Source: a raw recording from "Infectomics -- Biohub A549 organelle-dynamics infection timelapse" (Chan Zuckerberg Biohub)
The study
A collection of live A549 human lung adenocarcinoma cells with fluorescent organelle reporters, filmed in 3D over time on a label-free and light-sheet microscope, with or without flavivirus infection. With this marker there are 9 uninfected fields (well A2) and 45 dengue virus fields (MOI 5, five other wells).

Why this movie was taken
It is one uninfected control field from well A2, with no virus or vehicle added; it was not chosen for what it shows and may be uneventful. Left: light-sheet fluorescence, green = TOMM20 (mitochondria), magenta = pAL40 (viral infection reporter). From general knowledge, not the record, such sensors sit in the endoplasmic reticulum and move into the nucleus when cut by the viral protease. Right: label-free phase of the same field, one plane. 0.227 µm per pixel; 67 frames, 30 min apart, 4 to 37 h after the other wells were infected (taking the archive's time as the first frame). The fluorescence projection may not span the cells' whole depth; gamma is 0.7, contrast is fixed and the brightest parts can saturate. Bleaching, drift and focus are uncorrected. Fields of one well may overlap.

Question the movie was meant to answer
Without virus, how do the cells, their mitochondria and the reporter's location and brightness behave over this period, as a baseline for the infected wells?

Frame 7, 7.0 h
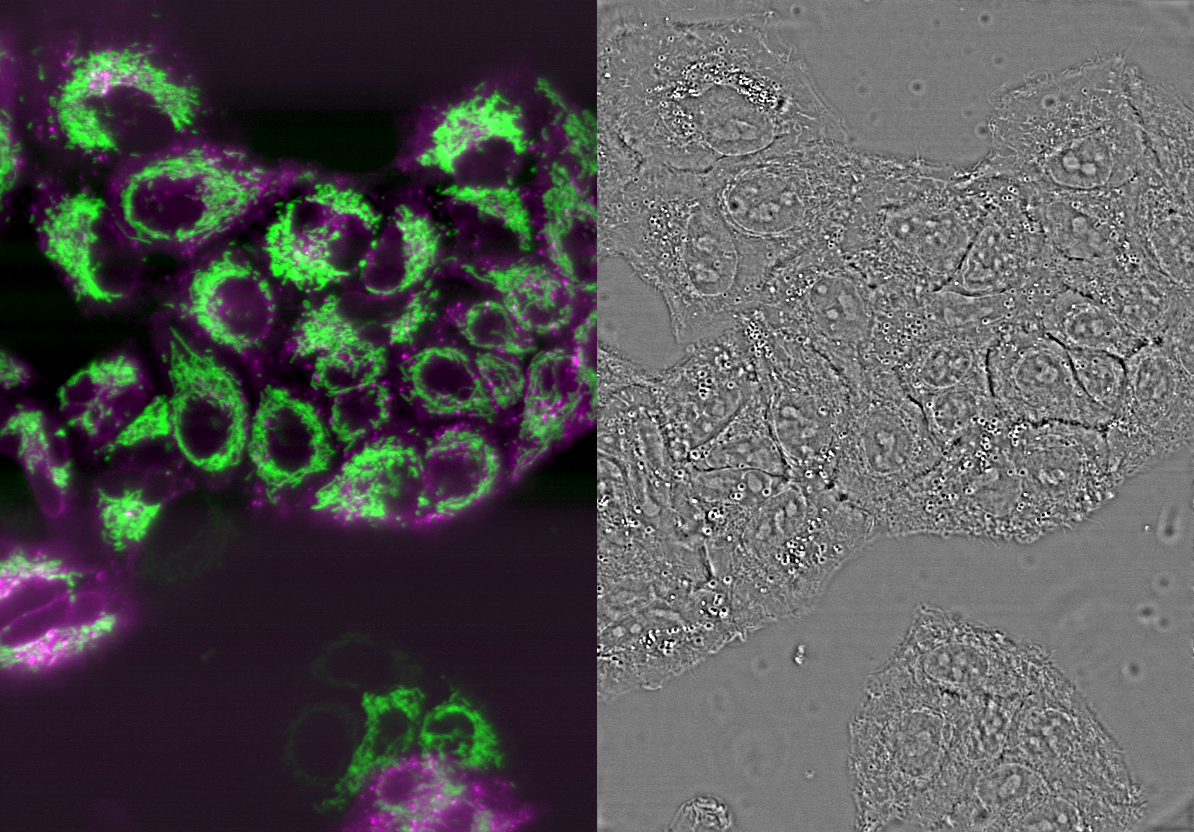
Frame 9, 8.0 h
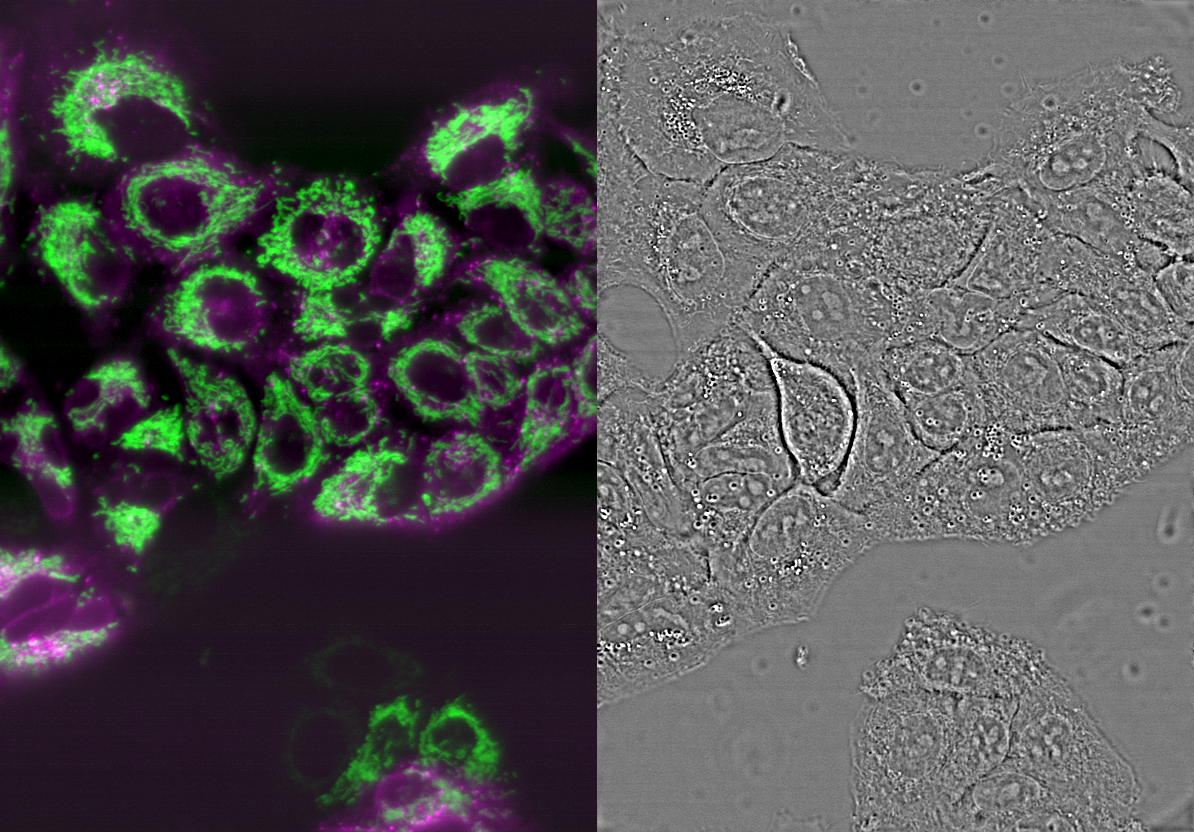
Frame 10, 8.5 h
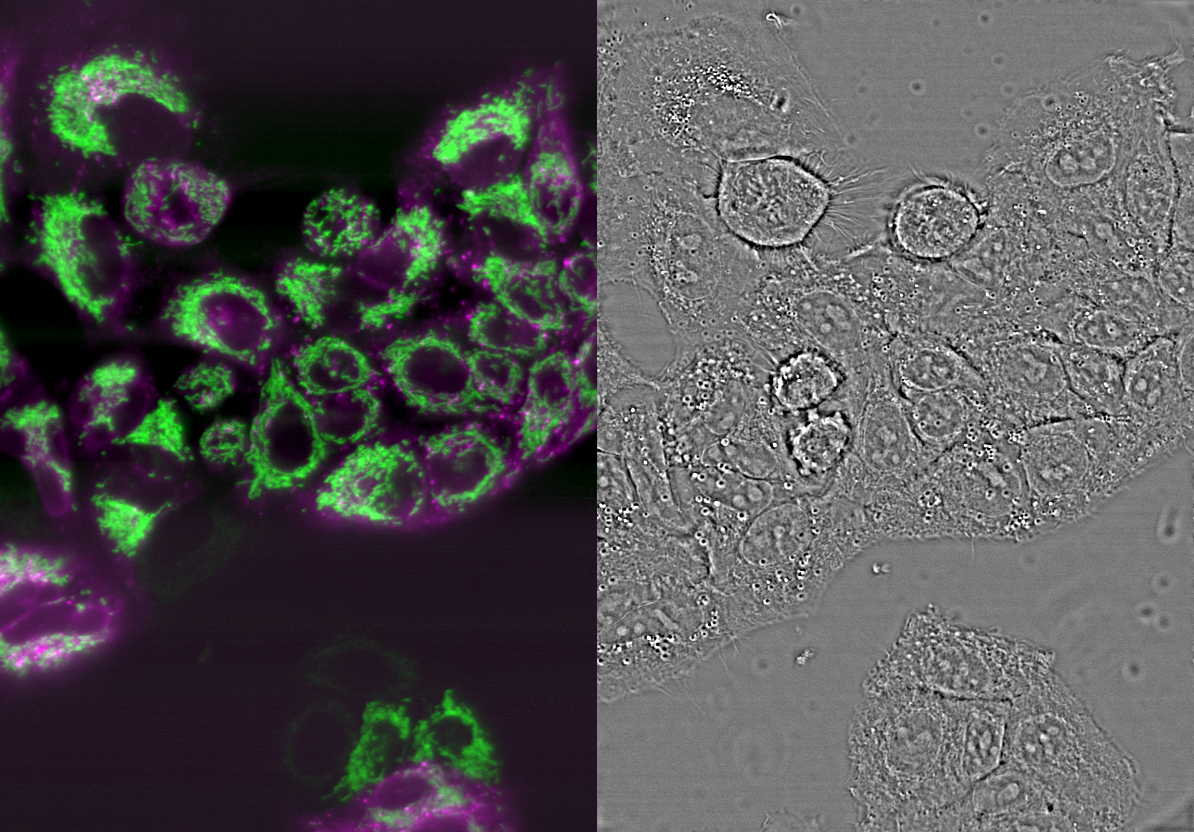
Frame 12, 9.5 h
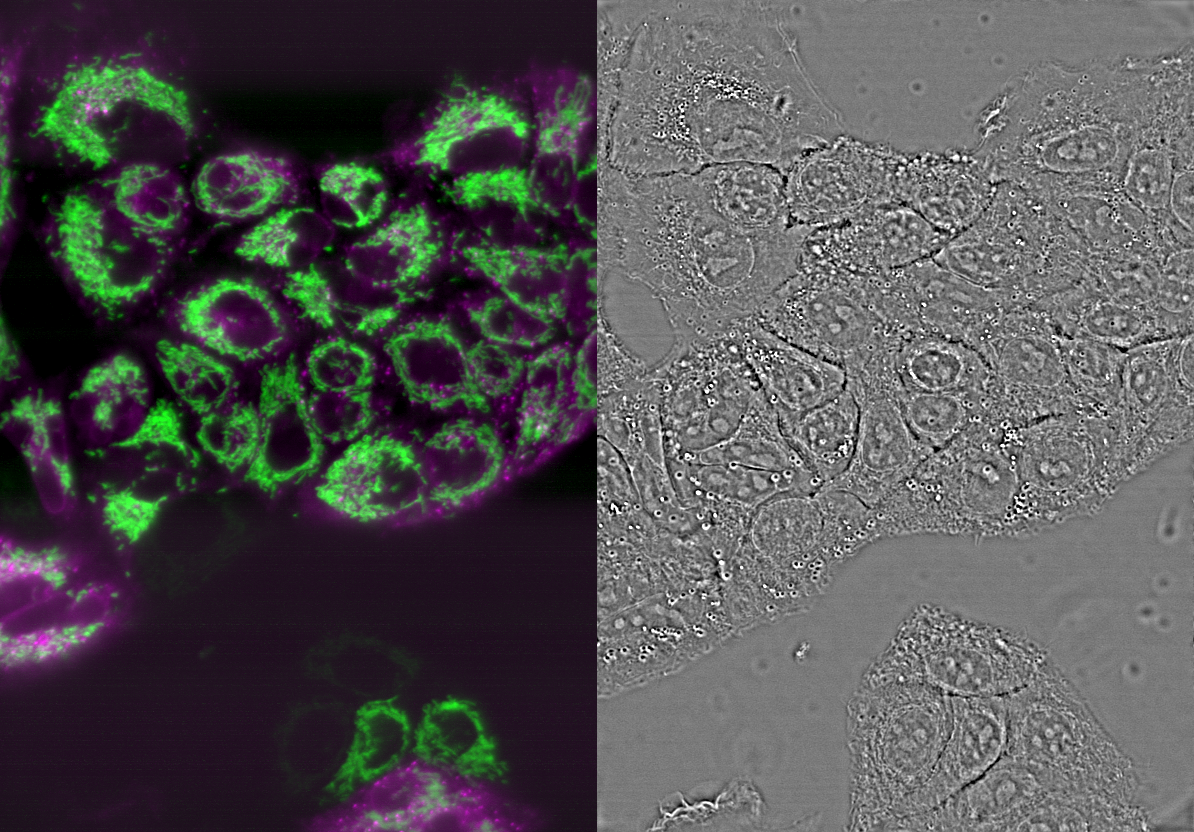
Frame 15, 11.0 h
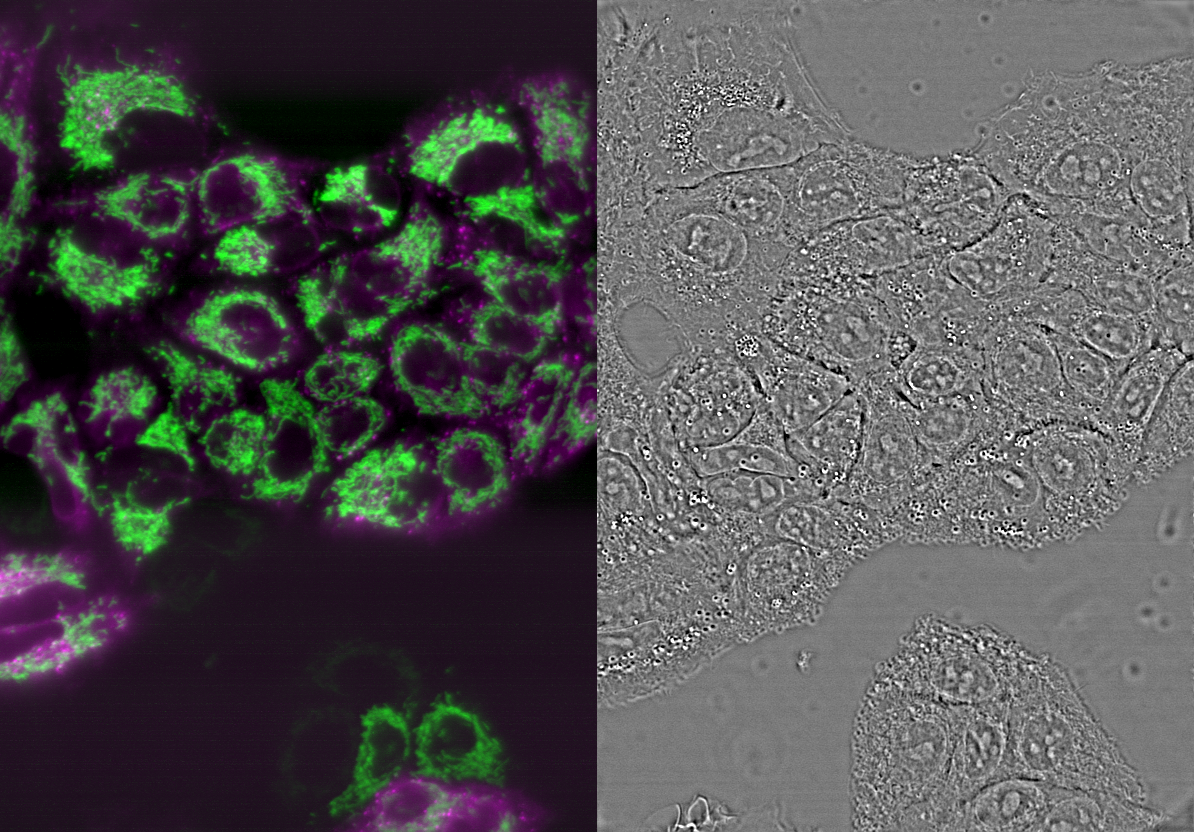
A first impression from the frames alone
Both daughters of one division seem to carry abnormal nuclei and coarse mitochondria, after a mother with early mitochondrial disruption. Seen: before rounding, the mother's mitochondria broke into a ring of short pieces with reporter puncta over the nucleus (about 6.5 to 8.0 h), unlike other cells, which mostly changed within 30 min of rounding. After the division, two new mitochondrial clumps appear where none lay before. Followed through the sheets, one becomes the two-nuclei cell with mitochondria packed between the nuclei, and the other becomes the neighbour with a main nucleus plus a small round lobe. Both keep coarse, dotted mitochondria around a reporter-rich core to 37 h. The notes call the second cell only a neighbour. Inference: one faulty mitosis may have affected both sisters, as expected from chromosome mis-segregation, or an organelle state may have been inherited. The sister identity rests on position between 30-min frames, so it is probable rather than proven.

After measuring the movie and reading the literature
One odd division gave two odd-nucleus sisters
One uninfected lung cancer cell with an already notched nucleus divided into a two-nucleus cell and a cell whose nucleus later split into lobes, but at least two of eight other inspected divisions in the same field gave similar pairs, so this family is not special.

The first reader saw two neighbouring uninfected cells with odd nuclei and suspected sisters. In this one lineage they are. The mother rounds at 8.5 h; at 9.0 h two isolated round daughters lie where one cell stood, and both can be followed to 37 h. The upper daughter holds two nuclei by 9.5 h and keeps them, with no boundary between them in phase. The lower shows two lobes at 9.5 h, but only in that frame; it then looks single, later bean-shaped, and clearly lobed only from about 19-22 h. The first daughter's fault therefore almost certainly dates from the division; the second's may, or may be later deformation.

The account of the mother changes. A notch filled with bright reporter is present at the first frame, 4.5 h before rounding. Reporter between the lobes was 1.8-5.2 times that within them from 6.5 h, against 0.88-1.35 in five other mothers, but an early frame gave 1.05, and phase suggests a single outline. The puncta over the nucleus thus probably occupy a cleft, though the fluorescence is a projection and could lay cytoplasm above or below one nucleus over it. Projection could likewise exaggerate lobes; it could not produce the two daughters or, given the single-plane phase, easily D1's two nuclei.

'Coarse mitochondria' is weak. They were thicker than typical at 13.5 h (93rd and 64th percentile) but below the field median in all ten later readings. Alignment was low in all eight readings from 23.5 h, mixed before. The sisters were also bright, which may make them look coarse. An inherited organelle state is not shown.

Nor is the family unique. I picked nine divisions by eye, not exhaustively or blind. At least three, this one included, left two lobed or segmented daughters; the mothers of the other two had no strong cleft. One notched mother of one, against two or more of eight, is no evidence that the notch matters. Lobed nuclei also occur in three of three other control fields, all one well, but no sister pairs were tracked there.

An error-prone mitosis in a cancer line is the best account, by inference. No DNA or spindle marker exists, and the chromosome zone resembled a neighbouring mitosis. Live imaging has already shown binucleate daughters from failed and incomplete multipolar divisions, untreated controls included (PMC5355243). What remains is a further example. Its use is as a caution: this uninfected baseline contains lobed and binucleate cells, so nuclear shape in infected wells needs a control count first.

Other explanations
1. Lobing common after division in this field (line instability, crowding or imaging stress), mother not special: at least 2 other sister pairs, lobed nuclei in 3 of 3 other control fields. About 55%, compatible with a mitotic origin. 2. D2 lobes by later interphase deformation: clear only from frame 31-38, single-looking in 14-16; against, two lobes in frame 12. About 35%. 3. Two overlapping cells seen as D1: against, one isolated rounded daughter in frames 11-13 and no line in phase; about 5%. 4. Re-fusion of a third daughter into D1 within a 30-min gap; about 10%. 5. Mother's cleft is prophase invagination, or reporter-bright cytoplasm above or below one nucleus flattened by projection: single phase outline and frame 3 reading favour it; notch at frame 1 speaks against prophase alone; about 40%. 6. Inherited mitochondrial state: thickness mostly not raised, mother mixed, unmeasured in pairs G and J; about 7%.

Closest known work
Nearest: PMC5355243 (passages opened). Live imaging: binucleate daughters arise from mononucleate mitoses, binucleate mitoses and incomplete multipolar mitoses; untreated controls binucleate in 0.92% (HBEC) and 7.19% (MeT5A) of divisions. Same: a binucleate daughter from an abnormal mitosis, including untreated cells. Differs: asbestos study, other cell lines, no mitochondria. What is left as new is one described A549 sister pair with a mitochondrial marker, without a mechanism. PMC13325660 (passages opened): spontaneous tripolar mitosis with viable, chromosomally variable progeny, MCF10A. PMC13761373 (passages opened): nuclear blebs typically form within 12 h after mitosis in fibroblasts, which bears on D2's later lobes. Abstracts only, not opened: PMC4891019, PMC3208627, PMC4910772, PMC8595210.

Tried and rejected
Thicker mitochondria as a lasting trait (10 of 10 readings from frame 31 below median). Odd chromosome zone as sign of a multipolar spindle (no difference). Notched mother as predictor (1 of 1 vs at least 2 of 8, no support). Watershed nuclear areas (leaky). Automatic mitosis detector (failed on known cases). Searches for inherited lobing or A549 sister correlation found no direct match.

